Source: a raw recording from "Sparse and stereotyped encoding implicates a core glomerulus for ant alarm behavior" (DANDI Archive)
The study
The authors image the antennal lobe, the brain's first smell centre, in living clonal raider ants (Ooceraea biroi). They ask how alarm pheromones are represented across its glomeruli and how alike this is between individuals. The collection covers alarm pheromones, general odorants and a paraffin oil control.

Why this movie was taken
It is one trial of the unilateral alarm pheromone set, not chosen for what it shows. A worker (98-104 days adult; ObirOrco-QF2, 15xQUAS-GCaMP6s, ie1-DsRed) received 0.75% 4-methyl-3-hexanol from 2.3 to 7.3 s. GCaMP6s in olfactory sensory neuron axons brightens as calcium rises. Right antennal lobe; up is lateral, right anterior, though the picture may be rotated or mirrored. Left panel: fluorescence, dim planes brightened. Right panel: largest rise over the first two volumes among the planes, black 0% or less to white +232%; falls are not shown. Two-photon, maximum projection of 8 of 33 planes (35-140 µm deep), so depth is lost; 40 volumes, about 1.2 s apart, 0 to 47.18 s; 0.385 µm per pixel. Sideways shifts were corrected per plane; depth drift and bleaching were not. Movement or drift can cause speckle, patches or bright edges at right.

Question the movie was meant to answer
Does calcium change in the antennal lobe around the odour, and if so where, when and for how long?

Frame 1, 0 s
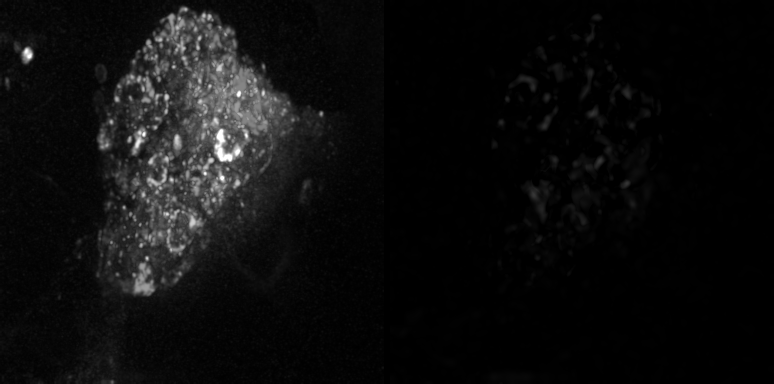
The right antennal lobe is at rest, about two seconds before the odour arrives. Olfactory sensory neurons in the antenna send their axons here. In insects generally, axons from neurons with the same receptor converge on one glomerulus, where they synapse onto projection neurons and local interneurons; a clonal raider ant has roughly 500 glomeruli. Orco, the shared co-receptor, drives GCaMP6s in these axons, so the signal reports calcium in the sensory input, not the lobe's output. An odour that opens receptor channels should send spikes down the axons, and calcium entering their terminals should brighten particular glomeruli. The stimulus, 4-methyl-3-hexanol, is an alarm compound of another ant, Tetramorium; this species' own identified ones are the related 4-methyl-3-heptanone and 4-methyl-3-heptanol (PMC9941220), which activate only a few glomeruli (PMC11265976). The odour will test which glomeruli respond, and for how long.

The axons already fill the lobe with resting fluorescence, as dense puncta that are probably terminal swellings. Several glomeruli appear as rings, suggesting that terminals crowd their rims. One ring, mid-lobe near the margin, is especially bright, but this could mean more GCaMP6s or denser axons as easily as higher resting calcium. The change map holds only faint, scattered patches, none standing out as an active glomerulus. This volume is itself half of the baseline, so the patches most likely reflect noise or slight movement, and spontaneous firing cannot be judged yet.

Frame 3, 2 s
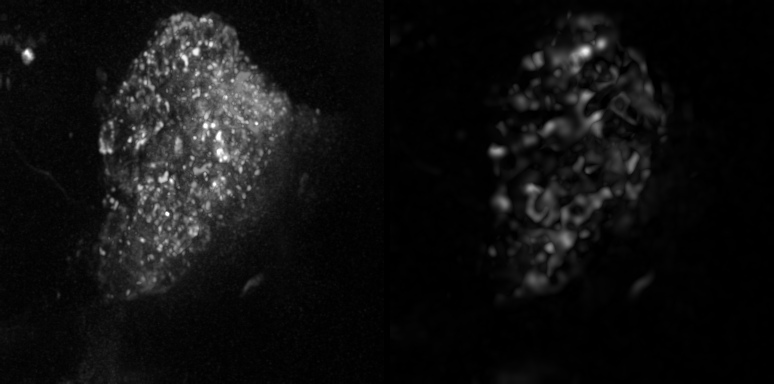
The brain has probably shifted in depth just as the odour begins, so this volume cannot yet show whether the sensory axons are responding. The ring-shaped glomeruli seen at rest have broken up or vanished, the especially bright ring is reduced to a short streak, and the bright cluster at the lobe's narrow end has gone. Calcium could not rearrange axons this way within a second or so; different layers of the lobe must be passing through the imaged planes. The shift began before the odour: a slender structure outside the lobe, perhaps a trachea or nerve fibre, had already appeared a volume earlier, when one ring had faded.

The change map now lights up across almost the whole lobe, but as arcs, rims and blobs rather than a few filled glomeruli, as displacement would produce. The axons show no matching overall brightening. Body movement or haemolymph pumping could have moved the brain. An early calcium rise could be hidden here, so a response must persist once the tissue settles.

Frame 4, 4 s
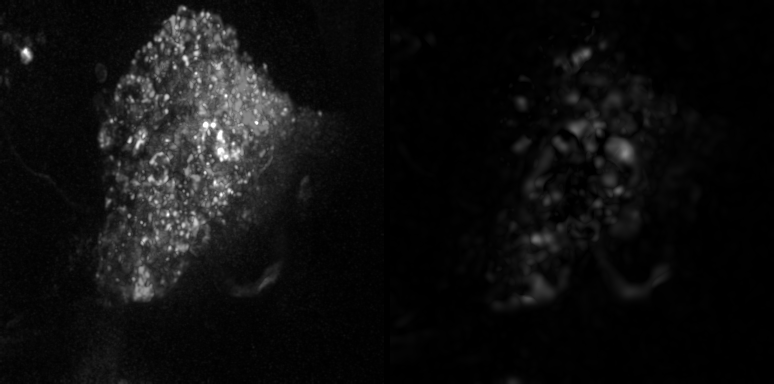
The brain is probably moving back toward its resting depth, and one glomerulus may be responding about 1.3 s into the odour. A ring-shaped glomerulus near the lobe's edge and the bright axon cluster at its narrow end are visible again, while most arcs and rims in the change map have faded. That fits the earlier reading of displacement: those rises went away as the tissue returned, even though the odour was still on.

The return is incomplete. A curved structure outside the lobe has lengthened and also registers as a rise, so movement still contributes to the map.

The best candidate is a smooth, filled patch about the size of a glomerulus, mid-lobe near one margin. It overlaps one side of the especially bright ring, where axon puncta are brighter than a volume ago, though not brighter than the ring was at rest. Sensory axons sharing a receptor for 4-methyl-3-hexanol could produce this as calcium enters their terminals. But such bright terminals could mimic a rise by shifting in depth. Persistence through the odour, then decay in still tissue, would favour calcium.

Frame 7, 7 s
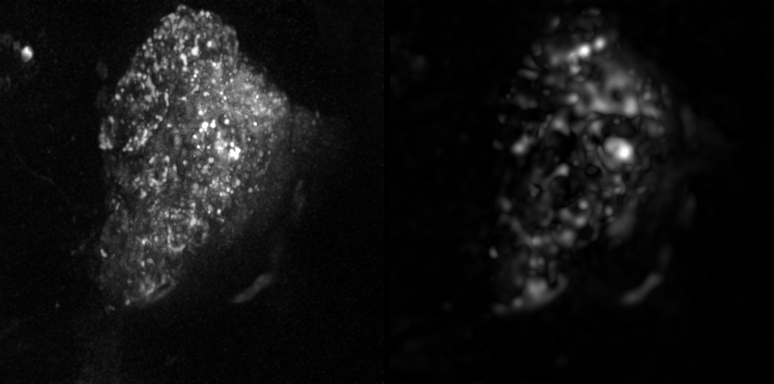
The sensory axons of one glomerulus may be responding to 4-methyl-3-hexanol, but the brain is probably leaving its resting depth at the same time. The mid-lobe patch has kept its place and filled shape over four volumes, holding steady at about 5 s and then roughly doubling up to the odour's end. Continued spiking and calcium entry into terminals would explain this, helped by GCaMP6s accumulating signal over seconds. A short row of spots near the lobe's broad end has also brightened steadily since 4 s and is a second, weaker candidate; however, it had already flared almost as strongly during the shift at 2 s.

The lobe's anatomy matched its resting state best at 4 s and has matched it less in every volume since. The outer structure has reappeared with a different shape, rings have emerged near the narrow end, and the patch now coincides with a tight cluster of bright puncta that was faint or absent earlier. The broad, mottled rise that appeared abruptly along the lobe's shoulder is probably displacement too. Because patch and displacement grew together, the strengthening does not favour calcium by itself. Decay after odour offset is the next test.

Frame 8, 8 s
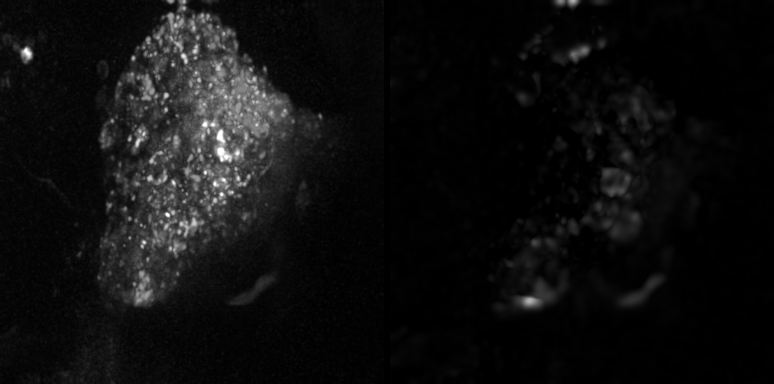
The odour ended about a second ago, but the brain has probably swung back toward its resting depth in the same volume and spoiled the first look at how the axons recover. The main mid-lobe patch has almost gone in one step. Its bright puncta have been replaced by the ring seen at rest, and the bright cluster at the narrow end is back, although the curved outer structure remains and new bright spots have appeared just beyond the broad end. GCaMP6s usually fades over a second or more after sustained firing, so falling calcium may contribute, but the patch's axons may simply have left the imaged planes.

A square, glomerulus-sized rise now lies farther toward the narrow end, with a rounder one beside it. They could be other glomeruli, perhaps with lingering calcium, but first appearing during movement makes displacement at least as likely. The row near the broad end persists at about a third of its 7 s strength, as a slowly decaying response would.

The patch's loss, coming with the tissue's return, does not cleanly pass the decay test.

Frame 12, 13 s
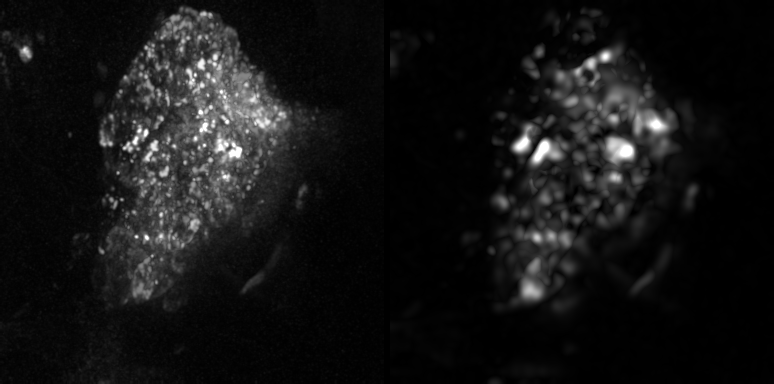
The brain held a nearly steady depth until about 12 s, then probably shifted sharply again in one volume, more than 5 s after the odour ended. At 13 s, ring-shaped glomeruli along one margin have broken up, the slender fibre outside the lobe has almost vanished, and rises cover almost the whole lobe. The strongest coincide with bright axon puncta that have moved or newly appeared, so this is unlikely to be a delayed burst of sensory firing. One of them is the mid-lobe patch itself: it returns to the same spot, over the same puncta cluster, at least as strong as at the odour's end. A rise that displacement can reproduce so closely without odour is weak evidence of a response.

The quieter volumes agree. The patch's site did not simply decay: it brightened faintly at 10 s, was blank at 11 s and brightened again at 12 s. The square, glomerulus-sized rise beside it also dimmed at 11 s and recovered by 12 s. Renewed spiking in both is possible, but small depth movements fit better. The row near the broad end did fade steadily after offset, as calcium might; the similar spots at 13 s lie about 5 µm away, so they may be other terminals. No odour response is yet secure.

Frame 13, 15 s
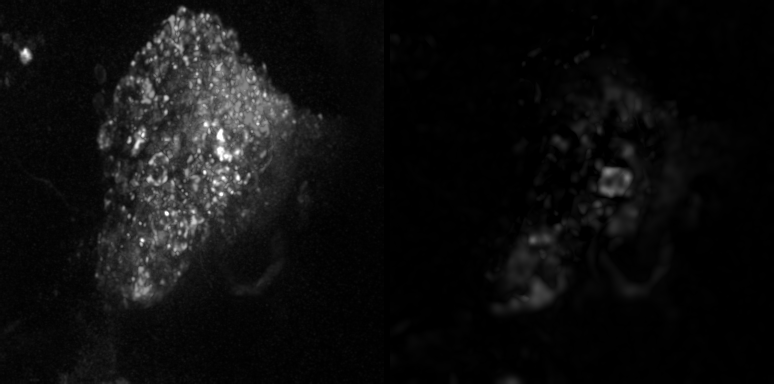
The brain has probably swung back within one volume, and the lobe-wide rises of 13 s have collapsed with it. Ring-shaped glomeruli have re-formed along one margin, the slender fibre outside the lobe is back, and the brightest rises, including those along the lobe's shoulder and in the broad-end row, have faded almost completely. Such a fast, reversible change, with the axon puncta rearranging each way, supports displacement over a delayed burst of firing.

The axons have not returned to their baseline depth, though: the curved outer structure is again visible and registers as a rise, as it did after odour offset. The square rise has also reappeared in its earlier place, now with a darker centre. Bright edges suit axon terminals crowding a glomerular rim, so this is probably one real glomerulus. But its return with this tissue position, over 7 s after the odour, suggests it is brought into the planes rather than newly activated. Long-lasting calcium there remains possible.

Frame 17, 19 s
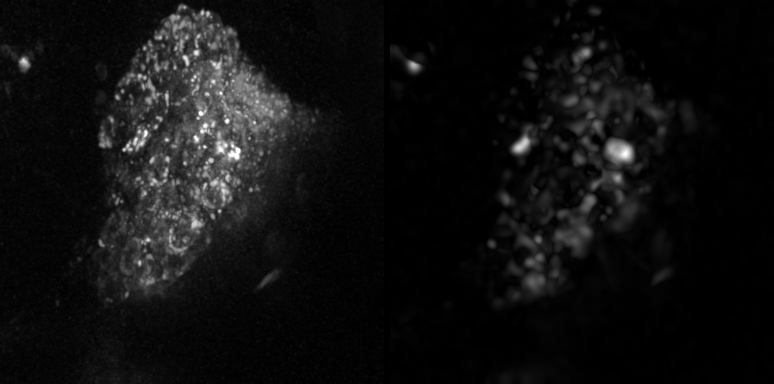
The brain is probably moving back and forth between a few depths, so the axons' changing signal mostly reflects which tissue is in the planes. The square rise disappears at 16 s, returns at 17 s in its earlier place, then disappears again. This makes long-lasting calcium there a weaker explanation, because GCaMP6s would have to fall and recover in step with the position of the tissue. The structure outside the lobe switches between a curve and a short oblique segment; the segment and a flare in a bright body away from the lobe appear together at both 16 and 19 s, with much the same speckle across the axons.

At 19 s, about 12 s after odour offset, two compact rises appear within one volume. One lies on a bright axon streak at the margin. The other is the mid-lobe patch seen during the odour: it sits in the same place to within about 1 µm, with the same shape and the same cluster of bright puncta, at nearly the same strength. Spontaneous firing is possible, but displacement fits better, and the patch's odour-time rise loses further support.

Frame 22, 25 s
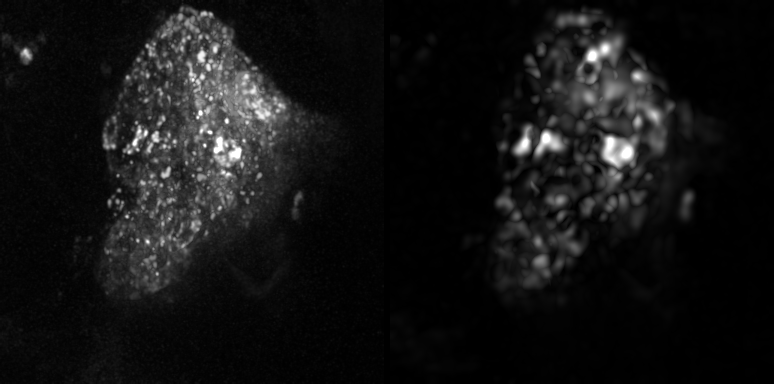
The lobe probably drifts between nearby depths until 24 s, then shifts much farther in one volume, so the axons still give no secure sign of delayed odour firing. The mid-lobe rise, at the site of the odour-time patch, stays in place but dims sharply by 21 s, recovers through 23 s, dims at 24 s, and is strongest now, about 18 s after the odour. The streak at the margin dims and recovers largely in step, and the square rise shows briefly again at 22 s. Separate glomeruli could fire together, but shared tissue motion explains this more simply, because both main rises lie on bright axon puncta that reshape as they change.

At 25 s the marginal rings have broken up, the curved outer structure has nearly faded and a different elongated body has appeared beside the lobe. A second rise now flanks the streak, and the shoulder brightens in patches, much as in the 13 s shift. Local calcium at the mid-lobe site remains possible, but by 23 s, with the axon pattern close to that at 7 s, the patch had matched its odour-time strength without odour. That weakens it further as a response.

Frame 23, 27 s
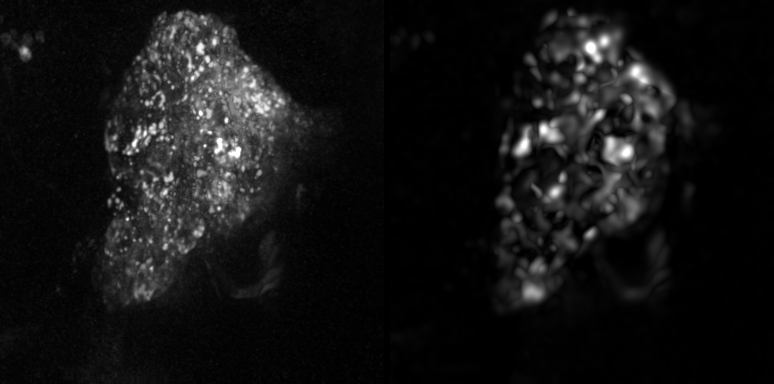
The brain probably moves again but does not return to its resting depth, unlike after the 13 s shift, and the axons still show no clear new firing. The elongated body beside the lobe fades, while the curved outer structure returns larger and faintly striped, perhaps as trachea or muscle. Inside the lobe, the shoulder rise regroups along the edge and new rises appear at the narrow tip and below the marginal streak, over puncta that have also rearranged.

The mid-lobe rise and the marginal streak's rise keep their places through this change, over 19 s after the odour, while the streak's inner partner moves about 4 µm. A glomerulus cannot move within the lobe in a second, so that partner at least reflects different axons entering the planes. Sustained calcium at the two fixed sites is possible. More simply, they may be bright terminal clusters thick enough in depth to stay in the planes, and since the baseline was imaged at another depth, they would keep registering as rises. Persistence alone therefore cannot identify an odour response here.

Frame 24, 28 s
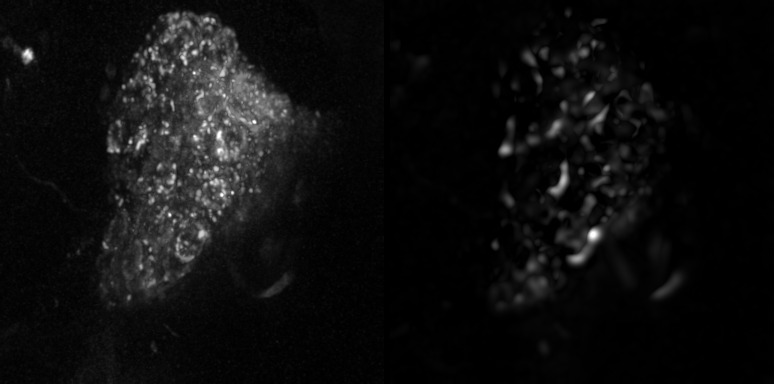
The brain has probably swung partway back toward its resting depth within one volume, and the broad rises in the sensory axons have collapsed with it. Ring-shaped glomeruli re-form along the margin, at mid-lobe and near the narrow end. The slender fibre outside the lobe returns, while the curved outer structure shrinks to little more than a short oblique segment. The axon pattern as a whole still matches rest poorly, so this is another intermediate depth.

The mid-lobe rise is gone, although a bright axon streak still lies there beside a ring. That streak no longer exceeds baseline, so it is probably ordinary resting fluorescence. Calcium could have fallen, but the shoulder and tip rises shrank in the same step, and GCaMP6s would rarely clear from so many glomeruli so abruptly. The 27 s idea of clusters thick enough to stay in the planes holds only for smaller shifts.

The strongest remaining rise follows one rim of the ring near the narrow end. An active glomerulus should brighten more evenly, so a slightly displaced rim is likelier.

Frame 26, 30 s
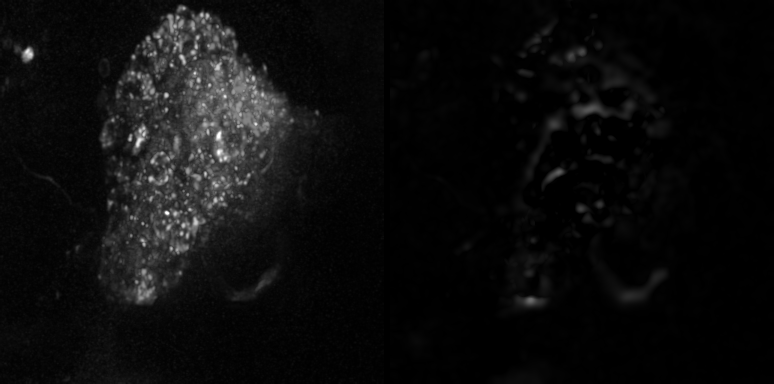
The brain has probably settled closer to its resting depth, and about 23 s after odour offset the sensory axons show almost no calcium above baseline. Most rises faded by 29 s, and no filled, glomerulus-sized patch remains at 30 s. Rings along the margin are clear, and the bright axon cluster at the narrow tip is back, as it was at rest. Whatever the odour did, no strong lasting activation is visible here, although falls below baseline would not show.

The rim rise near the narrow end disappeared within one volume, and its ring has now left the planes too, supporting displacement. The mid-lobe streak dims at 29 s and brightens slightly at 30 s without exceeding baseline, which fits resting fluorescence.

The return is still imperfect: the curved outer structure has lengthened again and registers weakly, while the few remaining rises are thin arcs, small spots and a band along the tip's edge. Slightly displaced tissue is likelier than new firing.

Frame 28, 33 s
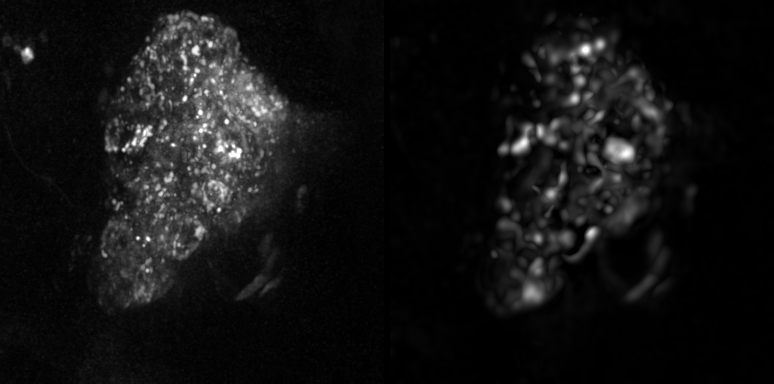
The brain has probably left its resting depth again, first slightly and then sharply, so the lobe-wide rises about 25 s after odour offset are unlikely to be a late burst of sensory firing. By 31 s a compact mid-lobe rise and a patchy one at the narrow tip have appeared, while the outer curve and slender fibre have barely changed. By 33 s rises fill most of the lobe, the curve has split into parallel strips, the fibre has nearly faded, and two ring-shaped glomeruli have emerged near the narrow end.

The filled mid-lobe rise is the best case for local calcium, because it came before the large shift and then strengthened in place. Yet its axons changed from a streak into a cluster of bright puncta, and rises at the marginal streak have returned alongside it, as at 25 to 27 s. That recurrence without odour suggests a repeated tissue position more than firing, and shows that a filled, glomerulus-sized shape alone cannot identify a response.

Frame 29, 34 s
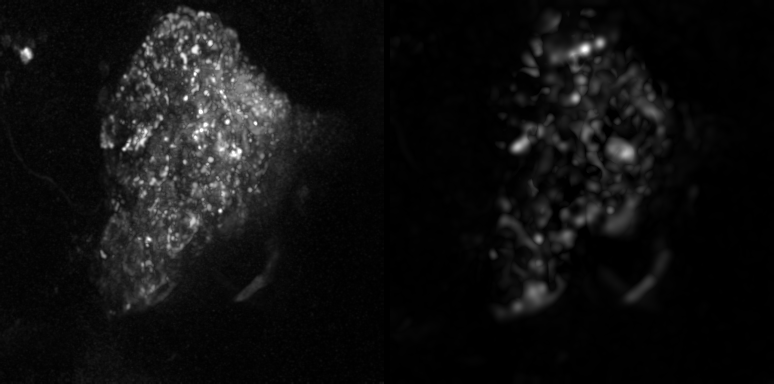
The brain has probably moved partway back toward its resting depth, and the sensory axons still give no secure sign of firing about 27 s after the odour ended. The slender fibre outside the lobe is clearer again, the parallel strips of the outer structure have merged into one, and the two rings near the narrow end have largely broken up. The bright rise along one ring's rim vanished with its ring, as a displaced rim should.

The mid-lobe rise keeps its place, filled shape and brighter corner but dims, as its cluster of axon puncta thins. Falling calcium would look like this too, since GCaMP6s fades over about a second. However, several rises beside the marginal streak faded in the same volume, while the streak itself and the broad-end row persist. Uneven loss across the lobe fits terminal clusters of different thickness leaving the planes, so movement remains the simpler explanation.

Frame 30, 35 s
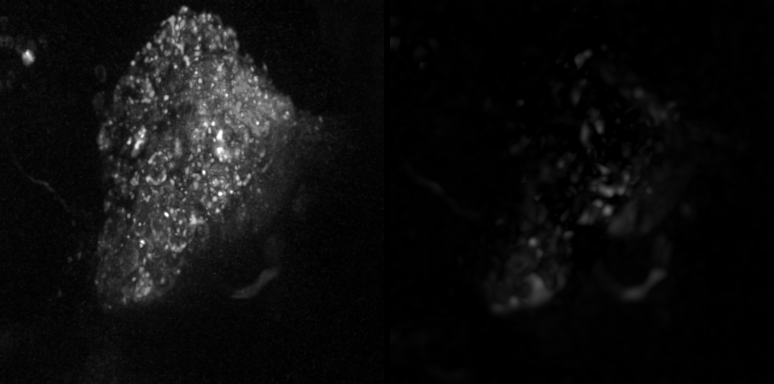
The brain has probably swung back close to its resting depth, and nearly all the rises in the sensory axons have gone with it, about 28 s after the odour ended. Ring-shaped glomeruli re-form along the margin and at mid-lobe, the slender fibre outside the lobe sharpens, and the outer structure bends back into a curve.

The filled mid-lobe rise, the marginal streak's rise and the broad-end row all vanish within one volume. The axons at mid-lobe still form a bright streak, now no brighter than baseline, just as at 28 s. This second matching loss makes the 34 s dimming look like the start of tissue return rather than calcium decay.

The return is incomplete, since the fibre and curve both register as weak rises. A dimmer rise persists at the narrow tip, and short arcs and spots now lie between mid-lobe and the narrow end. Local firing is possible there, but such fragments fit slightly displaced glomerular rims better.

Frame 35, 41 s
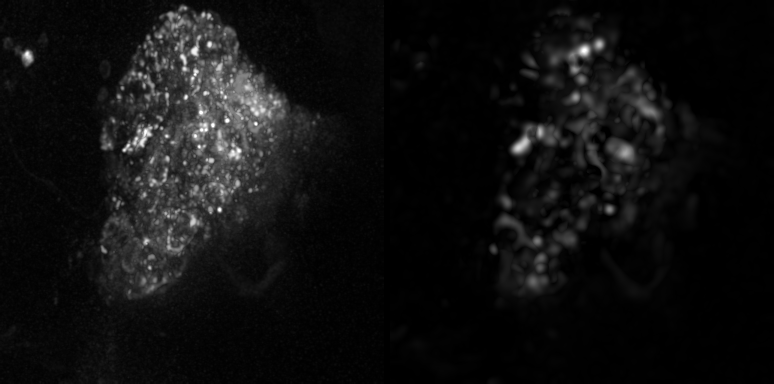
The brain has probably hovered near its resting depth until 39 s, then left it over two volumes, so the sensory axons' newest rises, about 34 s after the odour, are unlikely to be delayed firing. At 39 s the axons show almost no rise above baseline. The mid-lobe streak is vivid then, which again marks it as resting fluorescence.

By 40 s rises return at the marginal streak, mid-lobe and the broad-end row, and by 41 s they strengthen and spread to the shoulder and narrow end. Meanwhile the mid-lobe streak breaks into puncta, rings emerge near the narrow end, the tip's bright cluster disperses and the slender fibre nearly fades. The rise over two volumes would suit calcium entering terminals, but the same sites brightened together during earlier shifts without odour.

The broad-end row, a weak candidate at 7 s, also came at 36 s, vanished at 39 s and returned at 40 s. Its odour-time rise therefore loses most of its remaining support.

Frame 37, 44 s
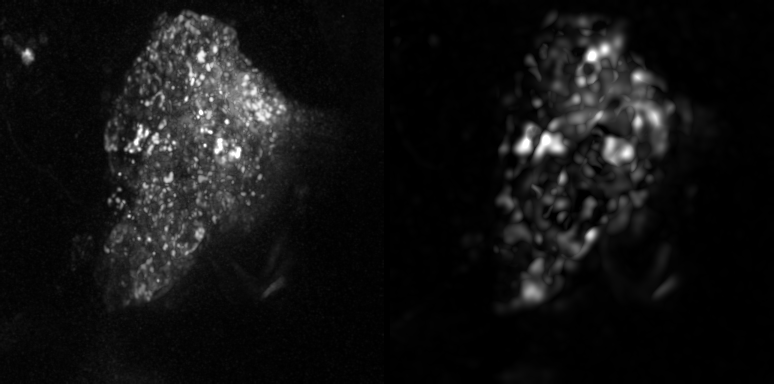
The brain probably eased back slightly at 42 s and then shifted sharply again by 44 s, so the strongest rises in this stretch, about 36 s after the odour, are unlikely to be sensory firing. At 42 s the slender fibre outside the lobe sharpens and the marginal streak's rise dims, although the mid-lobe rise holds. By 44 s the fibre has nearly faded, the outer curve has split into strips, and strong rises appear together at the margin, mid-lobe, shoulder, broad end and narrow tip.

The split strips recall 33 s, and the paired marginal rise recalls 25 s, which suggests the tissue is revisiting a similar depth. Larger, brighter axon puncta now occupy the mid-lobe and marginal sites, and a ring-shaped rise near the broad end suits a displaced glomerular rim.

The mid-lobe rise outlasting the marginal one at 42 s allows some independent calcium there, but terminal clusters of different thickness would also do this.

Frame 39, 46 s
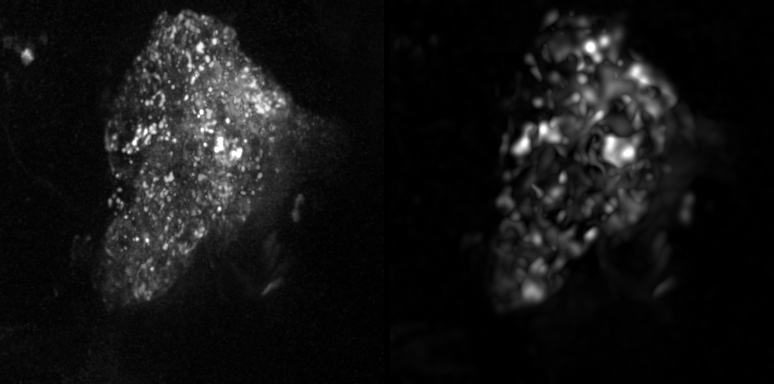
The brain probably stays displaced and retraces an earlier movement, so the sensory axons still show no secure firing almost 39 s after the odour ended. The elongated body beside the lobe reappears at 45 s and remains, alongside the mid-lobe and paired marginal rises. The axons and rises at 45 s closely repeat those at 25 s, and those at 46 s repeat 27 s. The inner rise of the marginal pair even makes the same move of 4 to 5 µm, and the shoulder rise again regroups along the edge. Firing in so many glomeruli would hardly recur in the same arrangement and order; tissue passing through the same depths would.

The narrow-tip rise vanishes at 45 s and returns at 46 s in the same place, while its axon puncta dim and recover. A brief gap in firing could do this, but GCaMP6s would have to fall and rebound within about two volumes, and the tip was also dim at 25 s and bright at 27 s.

The mid-lobe rise barely changes. Ongoing calcium there is possible, but its bright terminal cluster also stays in view, so its steadiness does not separate firing from displacement.

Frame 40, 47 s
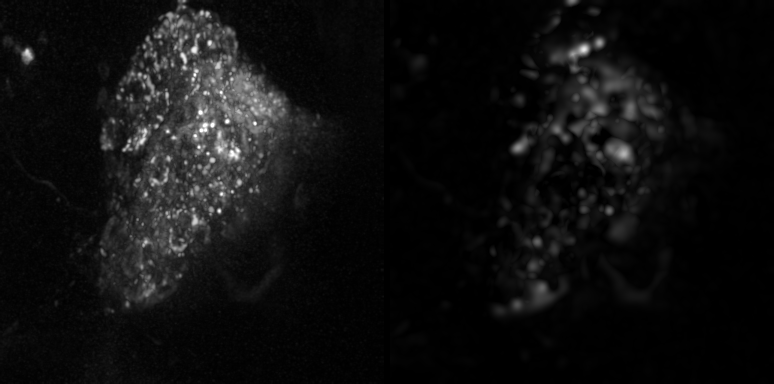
The brain has probably swung partway back toward its resting depth, and many rises in the sensory axons have dimmed with it, about 40 s after the odour ended. The slender fibre outside the lobe is clearer, the outer strips rejoin as a curve, and the elongated body nearly fades.

The mid-lobe rise shrinks to a smaller oval, losing the part over a group of bright axon puncta that has itself disappeared. The inner rise of the marginal pair vanishes and the shoulder's bright patches fade, while the broad-end row persists and the tip's rise spreads along its edge. Calcium may be falling at some sites, but loss that follows the puncta fits terminals leaving the planes.

The axon pattern now closely resembles that at 7 s. Without odour, the mid-lobe patch reaches about 60% of its strength then, and the broad-end row about 70%, so tissue position alone probably explains much of both odour-time rises. The recording ends without a secure odour response. This does not show that these axons ignored 4-methyl-3-hexanol; a brief or modest response could be hidden by the movement.

